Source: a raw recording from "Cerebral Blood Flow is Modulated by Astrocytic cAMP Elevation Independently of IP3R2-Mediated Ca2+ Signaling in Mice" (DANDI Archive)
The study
The authors ask whether a rise in astrocyte cAMP changes blood vessel diameter in mouse cortex, and whether this needs calcium release through IP3R2. The main tool is a light-activated cyclase, bPAC, in astrocytes; startle and whisker stimulation and IP3R2 knockouts serve as comparisons.

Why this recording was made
It is one of several startle sessions in mice carrying an astrocyte cAMP sensor, not chosen for what it shows; it may be uneventful. Awake female, 11 weeks, Mlc1-Pink Flamindo (brighter when cAMP rises; 560 nm excitation). One-photon macroscope view of the cortex from above, both hemispheres; vessels are dark, single cells not resolved. Left: fluorescence, fixed contrast, gamma 0.7. Right: smoothed change from the first 16 s, mid-grey none, white brighter, black dimmer, range ±3.9%. Blood volume, movement and bleaching also alter brightness; bleaching is not corrected, small sideways shifts are. Excerpt: raw frames 601-1200 of 7440 at 5 Hz, 4 averaged per frame (0.8 s), 0 to 119.2 s. Startle times are not stored; one probably falls near 24 s, inferred from other recordings. Scale not recorded; view may be rotated or mirrored.

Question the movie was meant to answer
Does the astrocyte cAMP signal change over the cortex around a startle, and if so when, where and in which direction?

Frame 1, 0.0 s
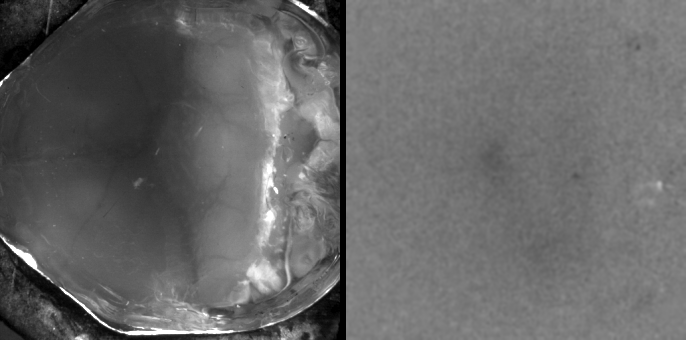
Astrocytes tile the mouse cortex and wrap its vessels with endfeet, so they sit between neurons and blood supply. Here they carry Pink Flamindo under the Mlc1 promoter, and its brightness reports cAMP. In other work, startle drives the locus coeruleus to release noradrenaline widely. Beta-adrenergic receptors on astrocytes can then raise cAMP through Gs and adenylyl cyclase, while alpha1 receptors raise calcium through Gq and IP3R2. cAMP tends to build over seconds and outlast the stimulus, because phosphodiesterases must clear it. The recording asks whether a startle does this across both hemispheres. Arterioles may also dilate, and the extra haemoglobin would absorb light and dim the sensor without any fall in cAMP.

The cortex now appears to be at rest. Large vessels cross it as dark lines; the long one meeting two diverging dark bands is probably the sagittal sinus splitting into transverse sinuses, which would make the brighter tissue beyond them posterior brain, perhaps cerebellum. Astrocyte signal sits near its baseline everywhere, as expected since this frame is part of that baseline. Faint dimming near the presumed sinus junction and along one branch more likely reflects blood volume fluctuation than local cAMP loss.

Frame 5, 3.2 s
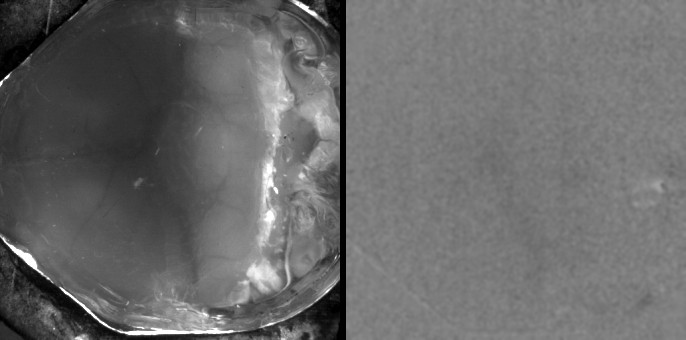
The resting cortex shows a small fluctuation in its large veins, with no evident astrocyte cAMP response. The dimming at the presumed sinus junction and along one diverging branch is clearest around 0.8 s, about 1% at the junction, lingers to 2.4 s, then largely fades by 3.2 s, while the cortex on both sides dims only about a quarter as much. That path and the quick final fade support the earlier blood volume reading: a dural sinus holding slightly more blood absorbs more light, then clears as it drains. Astrocyte cAMP would be expected to change more slowly and across the tissue, not chiefly along one venous channel.

The cause is probably a change in venous pressure, since thin-walled sinuses follow breathing and posture in an awake mouse, although other work suggests that dural vessels may also control their own calibre [PMC11931294]. A faint line at the window's edge at 3.2 s hints at slight movement, which could contribute. Vessel-linked changes this small are therefore part of the background against which any startle response must be judged.

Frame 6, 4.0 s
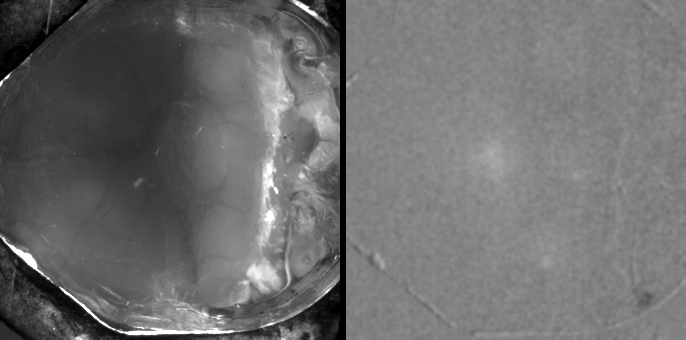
The sinus junction swings from slightly dim to slightly bright within 0.8 s, most simply because it now holds less blood and lets more of the astrocytes' light through. The brightening centres where the presumed sagittal sinus splits, the same place that dimmed earlier, and fades out into the neighbouring cortex. A cAMP rise driven by noradrenaline should build more slowly and involve both hemispheres, but most of the cortex stays near baseline.

The mouse probably moved at this moment, because the window's rim now shows as thin lines around much of its edge. In awake mice, a body movement or a change in breathing can shift venous pressure and press the brain toward or away from the skull, squeezing blood from the soft-walled sinuses. Slight tissue displacement or a focus change could produce the same brightening, and these frames cannot separate the two. Of two fainter bright spots, one lies at the outer end of a diverging branch, so the same venous change probably reaches that far; the other, within the posterior tissue, is too small to interpret.

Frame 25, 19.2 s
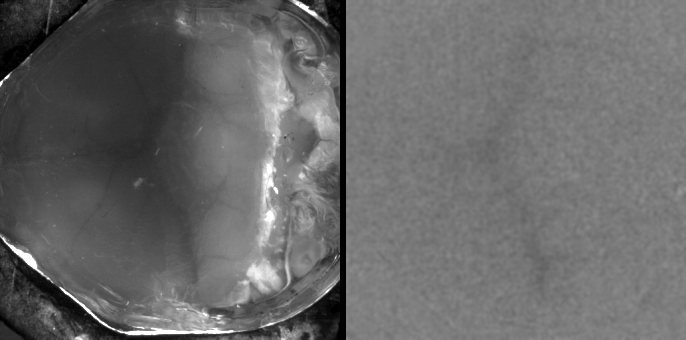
The large veins probably empty and refill again, while cortical astrocytes show no clear cAMP response. The junction's brightening fades by about 8.8 s, one branch stays faintly bright to 11.2 s, and the junction is slightly dim by 14.4 s. At 16.8 s the junction and that branch brighten more strongly than before; the junction brightens further to about 2% at 17.6 s, is back near baseline by 18.4 s, and both branches are dim by 19.2 s.

The mouse evidently moved at 16.8 s, since the window's rim and tissue at the far posterior margin both shift. This second pairing strengthens the link between movement and venous brightening. The dimming at 19.2 s comes with no clear rim shift, so refilling sinuses explain it better than displacement. In other work, spontaneous movement accompanies noradrenaline release, so cAMP could follow, but no cortex-wide rise has appeared 2.4 s later. The whole field is about 0.2% dim at 19.2 s, as it was at 0 s before brightening in between, so a slow swing in blood volume fits better than bleaching. This probably precedes the startle, although its timing is only inferred.

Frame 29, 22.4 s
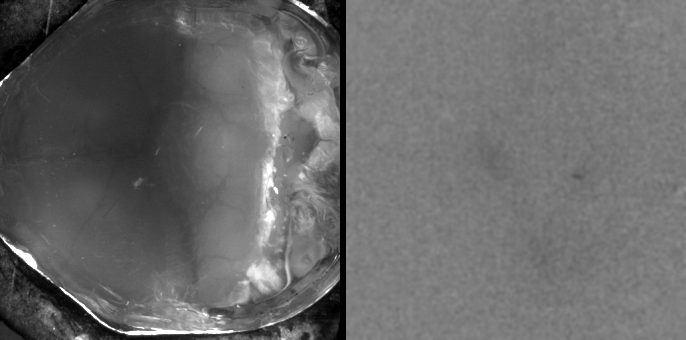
The sinuses stay slightly overfilled while cortical astrocytes hold cAMP near its resting level. The junction remains dim from 19.2 to 22.4 s, whereas the dimming along one branch loses its sharp outline and spreads faintly by 21.6 s. Blood is probably redistributing within the sinus system after the movement at 16.8 s. Some slow contribution from smaller veins or tissue beside the branch is possible, but the change is too weak to tell.

No cortex-wide brightening has emerged 5.6 s after that movement. If it did release noradrenaline, any cAMP response was too small to detect here, or was delayed or masked by blood and bleaching. A tiny dark spot appears in the posterior tissue at 21.6 s and persists at 22.4 s; a small vessel filling or slight displacement would fit such a confined change better than an astrocyte network response. This is probably the state just before the startle.

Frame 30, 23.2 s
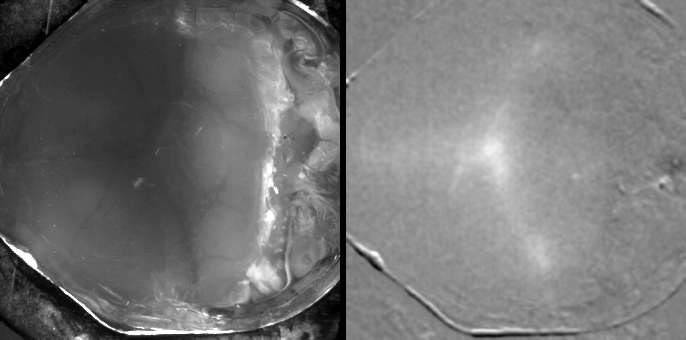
The large veins abruptly lose blood, probably because the mouse flinches, and more light from the underlying astrocytes escapes. Within 0.8 s the sinus junction goes from slightly dim to clearly bright, as do both diverging branches, a short tributary and, faintly, the presumed sagittal sinus. The window's rim and the far posterior tissue shift at the same moment, the third such pairing. Muscle contraction could change venous pressure or press the brain against the skull, though displacement or defocus may add to the signal. The tiny dark posterior spot is replaced by a bright one, which favours displacement there.

This is close to the inferred startle time, but spontaneous movement would look the same. The cortex beside the sinuses also lightens weakly. A vein-shaped change this fast is unlikely to be cAMP; if noradrenaline is now being released, a response should build over the coming seconds, away from the veins and in both hemispheres.

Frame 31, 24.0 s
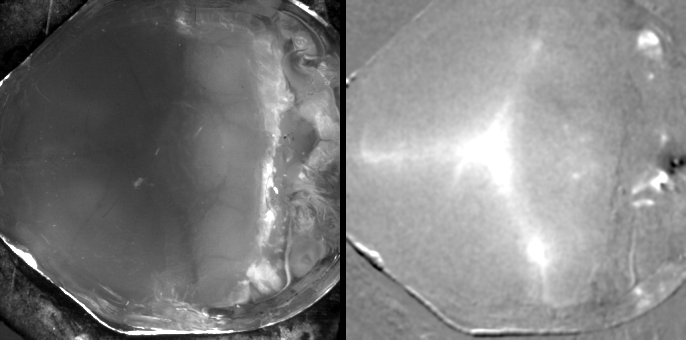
The venous system empties much further, the largest change so far and a plausible mechanical response to a startle. The sinus junction, modestly bright 0.8 s ago, now exceeds the display range. Brightening runs along the presumed sagittal sinus and both diverging branches, strongest at one spot on one branch. Tissue beyond the posterior margin, probably neck muscle or skin, shifts sharply, so a strong muscle contraction is likely. In other work, abdominal contraction in mice raises intracranial pressure and moves the brain, which could squeeze soft-walled sinuses. Still, displacement or defocus may contribute.

The cortex on both sides of the midline also lightens weakly, more evidently than in earlier movements. This could be the start of a cAMP rise, but smaller vessels losing blood, or light spreading from the sinuses, would fit its speed at least as well. Cortical brightening that persists or grows after the veins refill would favour astrocyte cAMP.

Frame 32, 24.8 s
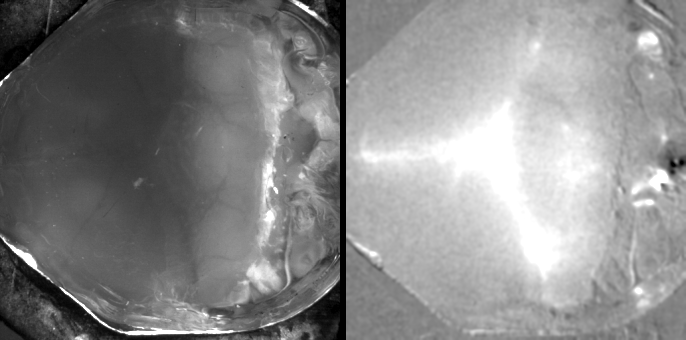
The sinuses empty further while the posterior tissue, already lightening, now brightens fastest. Within 0.8 s the junction climbs from about 5% to 6% above baseline, beyond the display range, and the saturated area runs almost continuously down one diverging branch, while the other branch responds much less. The presumed sagittal sinus also brightens further. The posterior tissue goes from about 2% to more than 3%, most around its middle, and the cortex of both hemispheres rises more modestly, from about 1.3% to 1.8%.

Much of the window's rim shows less shift than at 24.0 s, so displacement of the whole brain does not simply track this growing signal. That favours blood leaving the veins, but tissue at and beyond the posterior margin remains displaced, so a tilt or local movement could add to the posterior brightening.

Such breadth would suit noradrenaline raising astrocyte cAMP, but a rise this fast, in step with the sinuses, is more easily explained by smaller vessels also losing blood. Both could overlap; how long the cortex stays bright once the sinuses refill should help separate them.

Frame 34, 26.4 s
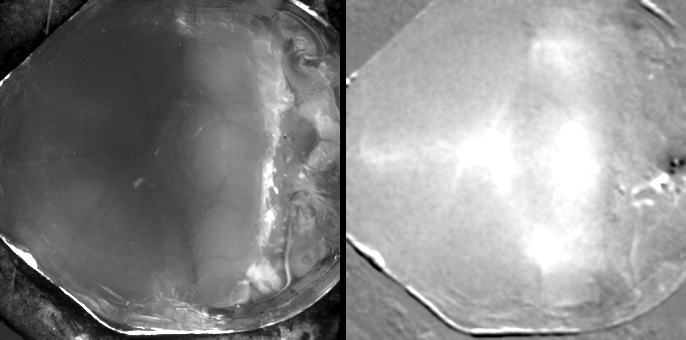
The sinuses begin to regain a little blood while the tissue around them keeps brightening, so the two start to diverge. From 24.8 to 26.4 s the junction eases from about 6.4% to 5.2% above baseline and the presumed sagittal sinus and both diverging branches lose only about a tenth of their brightness. Meanwhile the posterior tissue, probably cerebellum, brightens from 3.4% to 4.3% in broad patches centred on its lobes, and the cortex of both hemispheres also creeps up to about 2%.

Emptying of the sinuses alone explains this poorly, because the patches grow as the veins ease and do not follow them. Blood leaving small vessels throughout the tissue could do it. A cAMP rise in astrocytes, perhaps including Bergmann glia of the cerebellum, is also plausible, since noradrenaline reaches these cells in other work and a build-up over seconds fits. However, the window's rim shifts again from 25.6 s, so brain displacement could contribute.

The veins are still far from refilled, so the persisting cortical brightness cannot yet tell a tissue signal from lost blood.

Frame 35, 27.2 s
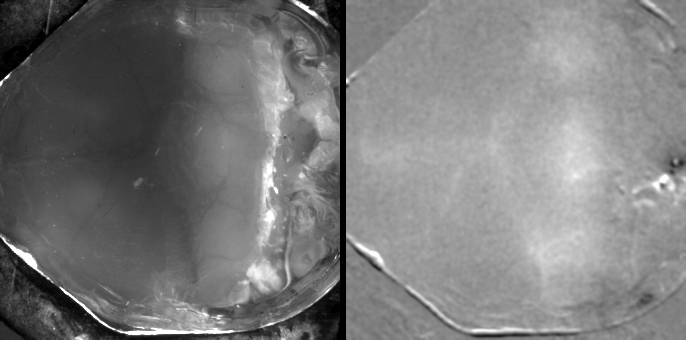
The sinuses and the tissue around them refill with blood together, taking away more than half of most of the brightening within 0.8 s. The sinus junction falls from about 5% to 1.6% above baseline and the sagittal sinus from 3.2% to 1.4%, leaving little contrast with the neighbouring tissue. The cortex on both sides falls from about 2% to 0.8%, still above rest. The posterior lobes lose less, from 4.3% to 2.4%, and are now the brightest tissue. cAMP cleared by phosphodiesterases would probably fall more slowly, so my earlier leaning toward a tissue signal is now weakened; blood leaving and then re-entering small vessels explains most of it better.

The window's rim and the tissue beyond the posterior margin stay displaced while the signal collapses, so a sustained shift alone did not produce it. Muscles may be relaxing, letting venous blood return. Arterioles could also be dilating after arousal, and that extra blood could hide a modest cAMP rise. The residual posterior brightness may be slower drainage or cAMP.

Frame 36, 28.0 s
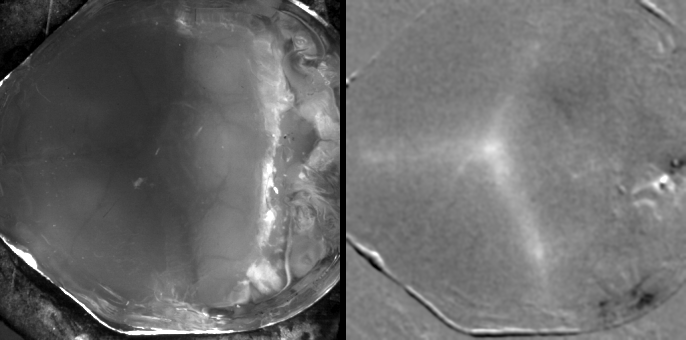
Blood keeps returning to the tissue faster than to the sinuses, so the venous Y stands out again against a dimmer brain. Within 0.8 s the cortex falls from about 0.8% above baseline to 0.3% below it, and the posterior tissue from 2.4% to about baseline. The presumed sagittal sinus and both diverging branches lose brightness too, but less than the tissue beside most of their length. Only the junction gains, from about 1.6% to 2.4%, which may mean that it gives up some blood again or receives more oxygenated blood. The window's rim stays displaced and tissue at the posterolateral margin newly darkens, so the mouse may still be moving or tensing.

The posterior brightening has lost its lobe pattern, leaving only a small bright spot and a slightly dim patch behind the fainter branch. That collapse is too fast for likely cAMP clearance, so the cerebellar cAMP rise I called plausible at 26.4 s now looks unlikely; blood volume or brain displacement fits better.

The cortex on both sides now lies below baseline. Blood refilling small vessels, perhaps through dilating arterioles, would explain this and could still mask a modest cAMP rise.

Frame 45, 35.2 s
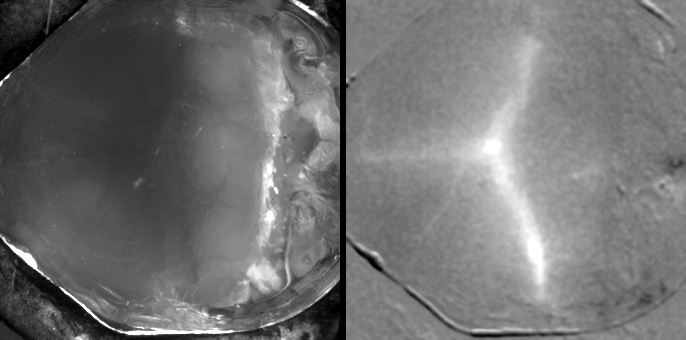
Blood filling smaller vessels briefly dims the brain, then the venous outflow brightens slowly. At 28.8 s both hemispheres and the posterior tissue darken to 0.6-1% below baseline, and fine branching vessels stand out dark, most clearly behind the fainter sinus branch. This supports my earlier idea of small vessels refilling, though arteriole dilation cannot be distinguished from filling veins. The order, large veins losing blood before cortical vessels gain it, resembles that reported when mice start to walk [PMC11931294]. The darkening eases by 30.4 s and is mostly gone by 32.0 s.

The sinus branches then brighten steadily, and by 35.2 s the junction and one branch exceed or approach the display limit. The window's rim hardly changes, so new displacement is an unlikely cause, and brief squeezing by muscle does not readily explain this slow climb. Sinuses may be draining gradually. Alternatively, increased flow may deliver more oxygenated blood, which absorbs less red emission. A thin cortical tributary also brightens at 35.2 s, favouring a venous source.

The cortex away from veins only returns to about 0.1-0.2% above baseline, while the posterior tissue passes baseline around 34 s and reaches 0.5% by 35.2 s. Neither is yet a clear astrocyte cAMP rise, about 11 s after the inferred startle.

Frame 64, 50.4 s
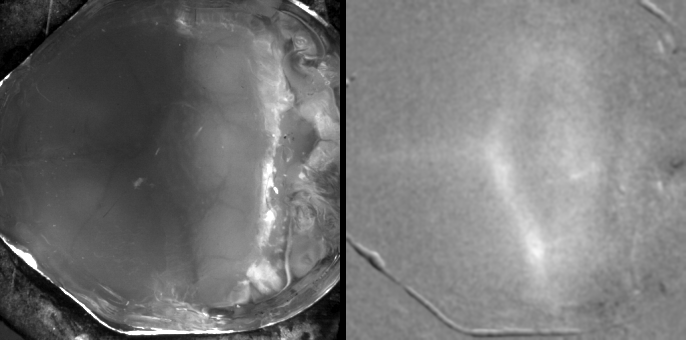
The large veins return slowly toward their resting state while the posterior tissue, probably cerebellum, brightens and the cortex settles slightly above its resting level. The junction starts to fade after about 37 s, but one branch stays near the display limit until about 43 s before weakening; by 50.4 s the other branch and sagittal sinus are faint. Such a decline suits gradual refilling, or venous blood losing extra oxygen as a flow increase subsides. The window's rim also shifts less, so slow relaxation of brain position may contribute.

The posterior brightening climbs from 0.5% at 35.2 s to 1.5% at 40.8 s and 1.8% at 50.4 s as a diffuse area between the branches, so it does not simply mirror the fading venous signal. Its build-up fits cAMP rising in cerebellar astrocytes better than the brief episode at 26.4 s did, but falling blood volume could equally produce it.

Cortex away from the veins also gains, reaching 0.3-0.4% on both sides by about 40 s and holding there. The rise is strongest beside the sinuses and near zero at the front, so scattered venous light or blood volume may explain it. A small, delayed cAMP rise is possible but cannot be separated from them.

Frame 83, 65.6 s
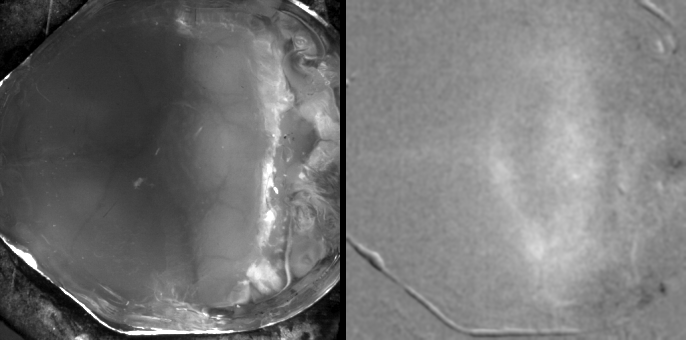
The sinus system continues its slow return toward rest while the posterior tissue, probably cerebellum, holds its brightening, so the two signals separate further. The stronger branch stays near 2% until about 60 s and then weakens to 1.5% by 65.6 s, leaving mainly a weak streak and the brighter spot at its outer end, while the sagittal sinus is barely traceable. This fade still fits slow refilling or falling venous oxygenation.

The posterior brightening, at 1.8-1.9%, now spans the middle and neighbouring lobes and exceeds most of the fading branch. Having lasted about 30 s, it is more compatible with raised astrocyte cAMP than the brief episode at 26.4 s was. The window's rim remains offset, but it had eased by about 41 s while this tissue brightened, so a lasting shift in position is a poor sole explanation; reduced blood volume or a change in focus remain possible.

Cortex away from the veins stays 0.3-0.4% above baseline in both hemispheres, about 42 s after the inferred startle. That duration would suit cAMP, and bleaching would work against it, but a change this small and strongest beside the sinuses could also be blood.

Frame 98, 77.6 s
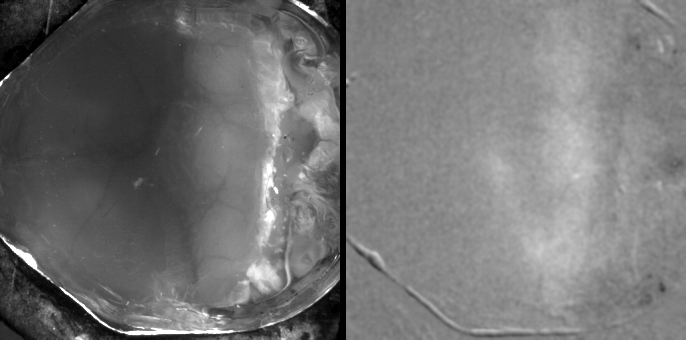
The sinuses come close to rest, the cortical brightening fades with them, and the posterior tissue, probably cerebellum, nearly holds its own. The stronger branch thins from a continuous streak at 65.6 s to a weak patch near the junction and a diffuse spot at its outer end, and the sagittal sinus is hardly traceable. That extends the slow refilling or falling venous oxygenation proposed earlier.

Cortex on both sides slips from about 0.35% to 0.2-0.25% above baseline as the junction falls from about 1.5% to 1%. This parallel suggests that part of the cortical change is venous or scattered light, although a small cAMP rise being cleared by phosphodiesterases would decline in the same way.

The posterior signal eases only from about 1.9% to 1.7% and forms a clearer band that reaches one lateral edge of the window. About 40 s of persistence could mean that cerebellar astrocytes still make cAMP nearly as fast as it is cleared. Widespread noradrenaline should also reach cortex, where the change is several times smaller; regional receptor or optical differences might explain that. Lower blood volume in this tissue remains an equal alternative, and a lasting focus change cannot be excluded.

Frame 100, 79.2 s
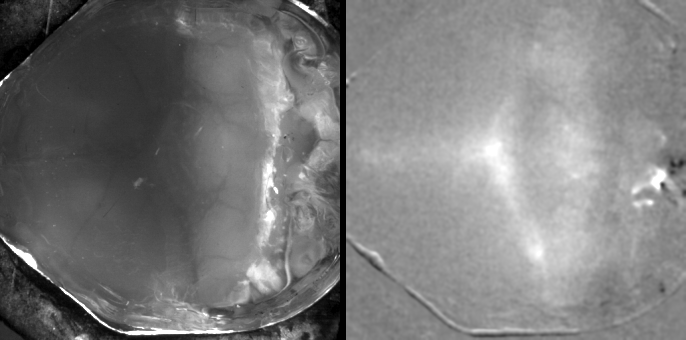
The sinuses abruptly lose blood again, ending their slow return to rest, most likely because the mouse moves or startles. Within 1.6 s the junction goes from a weak patch to near the display limit. One diverging branch brightens along its length with its outer spot, and by 79.2 s the sagittal sinus and the other branch reappear. The window's rim shifts most at 78.4 s, yet the venous signal keeps growing as the rim settles and tissue beyond the posterior margin, probably muscle, shifts sharply. As at 24.8 s, whole-brain displacement therefore does not track the signal, and muscle contraction altering venous pressure fits better, though a focus change may add to it.

The posterior tissue brightens only slightly at 78.4 s, and its plateau then looks patchier, so fast blood or position changes contribute there. The cortex of both hemispheres lightens weakly and too quickly to attribute to cAMP; any new noradrenaline-driven rise should outlast the venous change.

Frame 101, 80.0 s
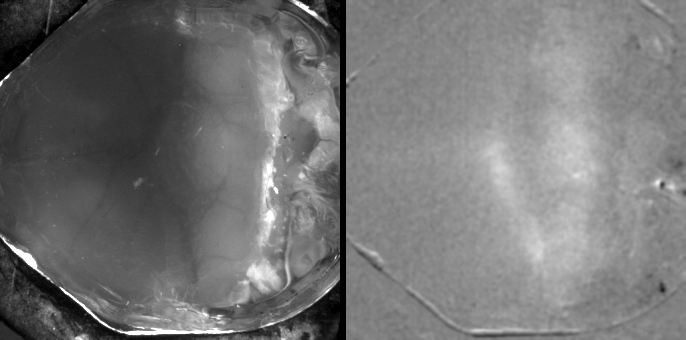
The sinuses regain blood almost as quickly as they lost it, so the fast phase of this second venous episode is over within about 2.4 s, shorter than the one after the inferred startle. Between 79.2 and 80.0 s the junction falls from 3.6% to 1.8%, the sagittal sinus and the weaker branch return close to their earlier level, and the other branch stays modestly bright as a diffuse streak. Tissue beyond the posterior margin also settles considerably, which suggests that muscles are relaxing and venous pressure is recovering. The window's rim remains offset as the signal collapses, so a steady displacement alone does not explain the brightening.

The cortex returns with the veins to its level before the movement, 0.2-0.3% above baseline in both hemispheres. Its extra lightening therefore looks like blood volume or scattered light rather than cAMP, although a slower response could still follow.

The posterior tissue keeps its brightening and again forms a more continuous band. This separates it from the brief venous change, but does not distinguish sustained cerebellar astrocyte cAMP from lower blood volume or altered focus.

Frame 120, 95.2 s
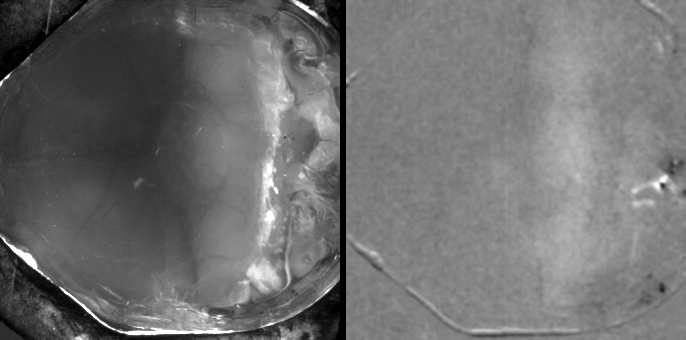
The sinuses finish refilling, and the astrocytes of the cortex show no sizeable delayed cAMP rise after the second movement. The tail is not quite smooth: branches, cortex and posterior tissue all brighten again slightly around 84-85 s without a new jolt, then decline together. The branch that stayed bright fades to near rest only by about 93 s, its outer spot lasting longest. Gradual refilling or falling oxygenation would fit a tail this slow.

At 94.4 s muscle or skin beyond the posterior margin shifts again, and the junction and the outer spot brighten by about 0.6% before settling by 96.0 s. Even this small movement therefore disturbs venous blood, though far less than the earlier ones.

Cortex on both sides gains only about 0.1% in the swell near 85 s and is back at baseline by about 92 s. A swell shared with the veins is better explained by blood than by cAMP, though a small response could be hidden. The posterior band falls from 1.9% to 1.3%, its first clear decline, so this movement added no sustained signal there. cAMP clearance or returning blood volume could each explain that decline.

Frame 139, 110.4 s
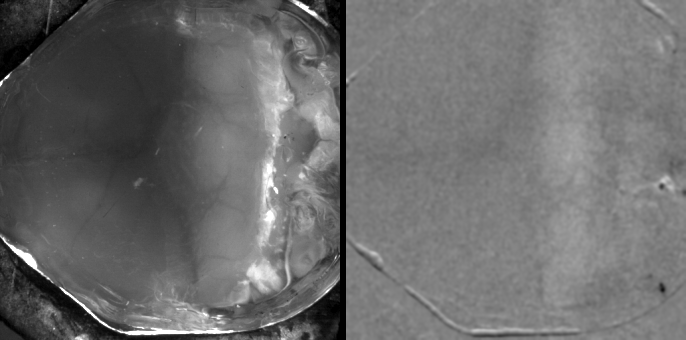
The brain settles into a quieter period, with most of the venous Y at or slightly below its resting brightness and no delayed cAMP rise in cortical astrocytes. The faint light near the junction disappears within about 1 s, and by 105.6 s the junction is about 0.6% dim, as is a trace of the presumed sagittal sinus. Full refilling, or a little more blood than at baseline, fits this. The muscle or skin shift seen at 95.2 s has largely settled by 97.6 s. A smaller one around 108.8 s again goes with a slight lightening of the junction and the branch's outer spot, so even minor movements nudge venous blood.

The posterior band persists but weakens from 1.3% to 0.7% while the window's rim offset stays nearly unchanged, so the band does not simply follow brain position. Slow cAMP clearance in cerebellar astrocytes could do this, but so could blood returning to the tissue. The cortex on both sides slips only to about 0.1% below baseline, so a field-wide change or bleaching explains little of the decline. About 31 s after the second movement, any cortical cAMP response remains undetected.

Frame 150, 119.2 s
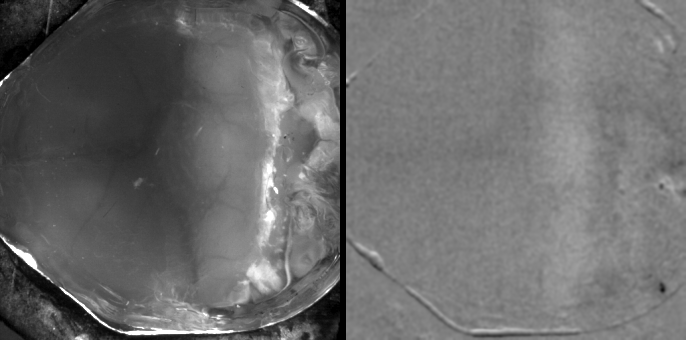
The brain stays near rest to the end of the excerpt, interrupted by one small movement that briefly empties the veins a little. From 114.4 s muscle or skin beyond the posterior margin shifts, and by 115.2 s the junction rises by nearly 1% from its slightly dim state, the dimness along the presumed sagittal sinus lifts, and the posterior tissue lightens too. The change fades over about 3 s, and the junction and sinus are faintly dim again by 118.4 s. A small, short-lived drop in venous blood fits better than cAMP, so movements seem to disturb venous outflow to very different degrees.

The posterior band persists at about 0.7% with little further loss, the window's rim still offset. Residual cerebellar astrocyte cAMP remains unseparated from changed focus or blood volume.

Cortex away from the veins ends at or just below baseline in both hemispheres, about 95 s after the inferred startle. Whatever lifted it slightly between about 37 and 90 s has gone, and bleaching has not carried it far below baseline. This excerpt therefore shows no lasting cortical change, and the weak transient rise cannot be assigned to cAMP.

